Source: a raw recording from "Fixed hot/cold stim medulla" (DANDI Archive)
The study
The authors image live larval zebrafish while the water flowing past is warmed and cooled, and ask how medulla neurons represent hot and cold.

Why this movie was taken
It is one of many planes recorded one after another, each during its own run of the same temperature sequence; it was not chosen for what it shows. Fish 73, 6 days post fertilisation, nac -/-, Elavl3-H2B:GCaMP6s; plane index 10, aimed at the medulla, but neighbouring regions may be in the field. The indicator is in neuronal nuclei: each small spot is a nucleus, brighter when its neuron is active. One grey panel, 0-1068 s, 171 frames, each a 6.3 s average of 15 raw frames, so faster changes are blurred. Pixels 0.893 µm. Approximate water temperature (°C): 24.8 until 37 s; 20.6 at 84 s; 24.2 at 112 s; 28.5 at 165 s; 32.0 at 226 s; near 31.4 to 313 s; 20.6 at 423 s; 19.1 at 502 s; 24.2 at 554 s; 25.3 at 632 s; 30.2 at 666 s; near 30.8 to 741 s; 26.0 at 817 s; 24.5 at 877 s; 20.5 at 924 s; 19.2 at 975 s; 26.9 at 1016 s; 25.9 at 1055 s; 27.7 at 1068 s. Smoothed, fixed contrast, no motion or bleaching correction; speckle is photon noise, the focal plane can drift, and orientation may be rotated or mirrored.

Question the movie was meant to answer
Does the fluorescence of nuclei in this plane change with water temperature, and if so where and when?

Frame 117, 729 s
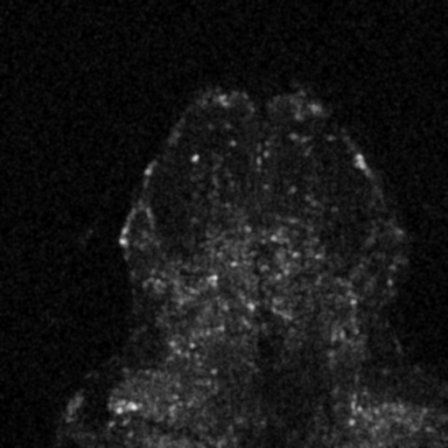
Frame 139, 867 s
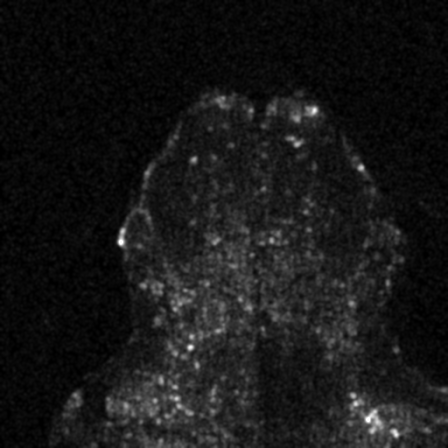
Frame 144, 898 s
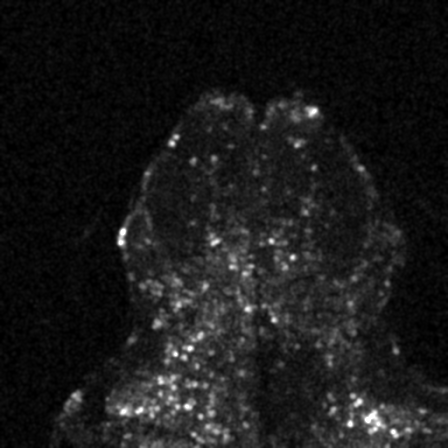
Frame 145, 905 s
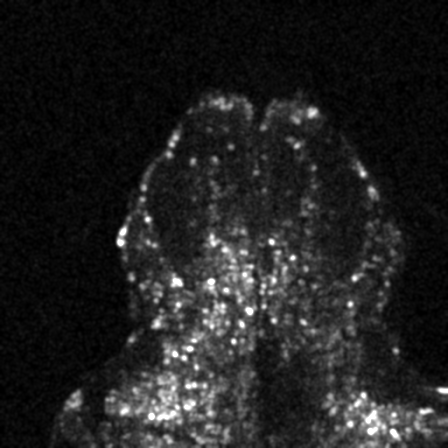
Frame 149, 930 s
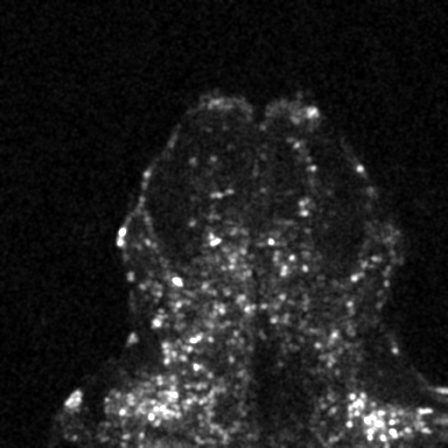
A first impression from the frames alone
A slowing of the third cooling acts as a natural test: broad-tissue activity dips when cooling slows and returns when it resumes. Seen: many nuclei stand out at 792-823 s, fewer at 854 s, and many again at 880-911 s. Background temperatures give a fall of about 4.8 °C from 741 to 817 s, only about 1.5 °C from 817 to 877 s, then about 4 °C by 924 s. At 854 s the water is colder than at 792 s but the tissue is dimmer. Inference: a pure cold-level signal would not dip, so most cells follow cooling rate or adapt with a time constant of tens of seconds. Neither earlier cooling contained this within-ramp control.

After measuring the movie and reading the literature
Cold-driven brain activity sags when cooling slows
In a young zebrafish, many hindbrain cells that brighten as the water cools became dimmer while the cooling was slow, although the water was still getting colder, then brightened again, so their signal is not simply a reading of how cold it is.

Tests that could not be run, or went against the reading, come first. There is no tail record, no exact temperature trace and no depth stack. Fish 94 does not dip: only 83 of 266 active nuclei fell and its mean rose. Coldness multiplied by cooling rate, which fits the overall trace well, predicts the wrong sign in the main movie and in four of the five dipping recordings.

What is seen: in this plane, 131 of 154 active cold-responsive nuclei fell in held-out frames while the water was still cooling slowly. The 244-nucleus mean went 0.94, 0.55, 1.41, against 0.18 in hot water. Both sides took part, and frames 134-144 show it by eye. The three other planes of fish 73 repeat it at half the strength; fish 72 shows a small dip.

Could imaging or processing make it? Nuclei were selected on earlier coolings, and the unregistered movie shows the same counts. It is a single optical plane, not a projection; 6.3 s averages blur onset by a frame but cannot make a dip lasting tens of seconds, though they can hide brief movements. Display is fixed and saturation low. The recording was used whole. Focus is a poor explanation in the main movie but cannot be dismissed for fish 72, where texture and non-cold nuclei changed.

What it means is inferred. A thermometer cannot give the fish 73 result: the dip value was first crossed at 28.0 °C, three degrees warmer. Near 25 °C the cells read 1.56 in fast cooling, 0.55 in slow cooling and 0.21 when steady, and 214 of 244 faded through the second cold hold. Pure rate predicts too much early response. Cold-gated adaptation of 20-30 s fits best but is too shallow here and wrong for fish 94. Movement or arousal probably adds: the event-sensitive half of nuclei dipped more, although 88 of 122 insensitive nuclei also fell.

So the first reader's observation is right and its inference partly right. A pure level signal is excluded for fish 73; 'most cells' holds for active cells in fish 73 planes, not for cells silent before the slow stretch nor for fish 94. Rate is not separated from adaptation.

The nearest work, mouse spinal projection neurons (PMC8374708), already shows cold-level responses that fade and respond again. What is left is a larval zebrafish hindbrain case at gentle rates, with no source paper found (a check is only the record).

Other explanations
PURE COLD LEVEL (3% in fish 73): predicts 0.32 to 0.55, a rise. The dip value was first crossed at 28.0 °C, so about 3 °C of unlisted rewarming would be needed. Not excluded for fish 94, whose rise fits a level component.
PURE COOLING RATE (5%): predicts a dip, but poor held-out R2 (0.12-0.35) and too much early response.
MOVEMENT OR AROUSAL (15% as sole cause, 40% as a contributor): no tail record, so untestable directly. Plane 12 has a clear whole-field event with image jump at 791 s and plane 8 a shift near 797 s, both just before their declines. In the main movie the event-sensitive half dipped more (0.91 to 0.46) than the insensitive half (0.97 to 0.65). But from 822-835 s, after those events, 157 of 238 and 125 of 196 nuclei still fell.
FOCAL SHIFT (7%): in the main movie in-plane change was about 0.1-0.4 px; texture of tissue not tracking cooling matched at r=0.893 across the dip versus 0.892-0.904 within states, brightness down 2%. Planes at four depths dip. Against this defence: in fish 72 the match was lower across the dip (0.860) than within states (0.907-0.921), brightness rose 5%, and non-cold nuclei rose -0.03 to 0.19, so its small dip may include focus change; plane 13 was slightly lower too (0.839 versus 0.850-0.869). No true depth stack was available.
BLEACHING: excluded by recovery.

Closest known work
PMC8374708 (opened in passages) is nearest: mouse lamina I projection neurons respond to cold level yet fade at a held cold temperature and respond again to a further fall. Same: level plus adaptation. Different: mouse spinal cord, ramps 0.2-2 °C/s, no slow stretch within a ramp. Left as new: the same kind of behaviour in larval zebrafish hindbrain at gentle rates (below 0.1 °C/s), seen as a sag during continuing cooling.
PMC9946826 (opened in passages): mouse cortex has transient and sustained cool cells; transient ones ignore slow onsets, and cooling is coded relative to adapted temperature. Different species, region and rates.
PMC10624821 (opened in passages): fly neurons follow temperature rate whatever the direction; these cells are cooling- and level-dependent.
PMC12151342 (opened in passages): larval zebrafish swims depend on temperature derivative; neuron responses are modelled, not recorded in slow cooling.
PMC10611468 (opened in passages): thermal thalamus review; passages read do not report it.

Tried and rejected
Tests needed and their outcome: selection-independent nuclei, held-out frames and hot-plateau null (passed); other planes and fish (4 of 5; fish 94 failed); event-insensitive nuclei and late pre-dip window (passed in fish 73, weak in fish 72); sign of the dip in the models (level x rate failed; gated adaptation partial); focus texture (passed in main, weak in fish 72). Could not be run: tail movement, exact temperature at the fish, depth stacks, randomised or repeated slow stretches, raw frames at full rate.
Dropped: an earlier suggestion that coldness is multiplied by rate; in-plane drift as a thermometer, because it relaxes during holds; a general link between sustained cells and less dipping (Spearman -0.23 to -0.40 in four recordings, but -0.11 and not significant in plane 13 and fish 94).
The first reader said earlier coolings contain no such control; the second cold hold already shows decay during slow cooling, so only the recovery is special to the third. One script stopped on fish 94; it was completed in checks.

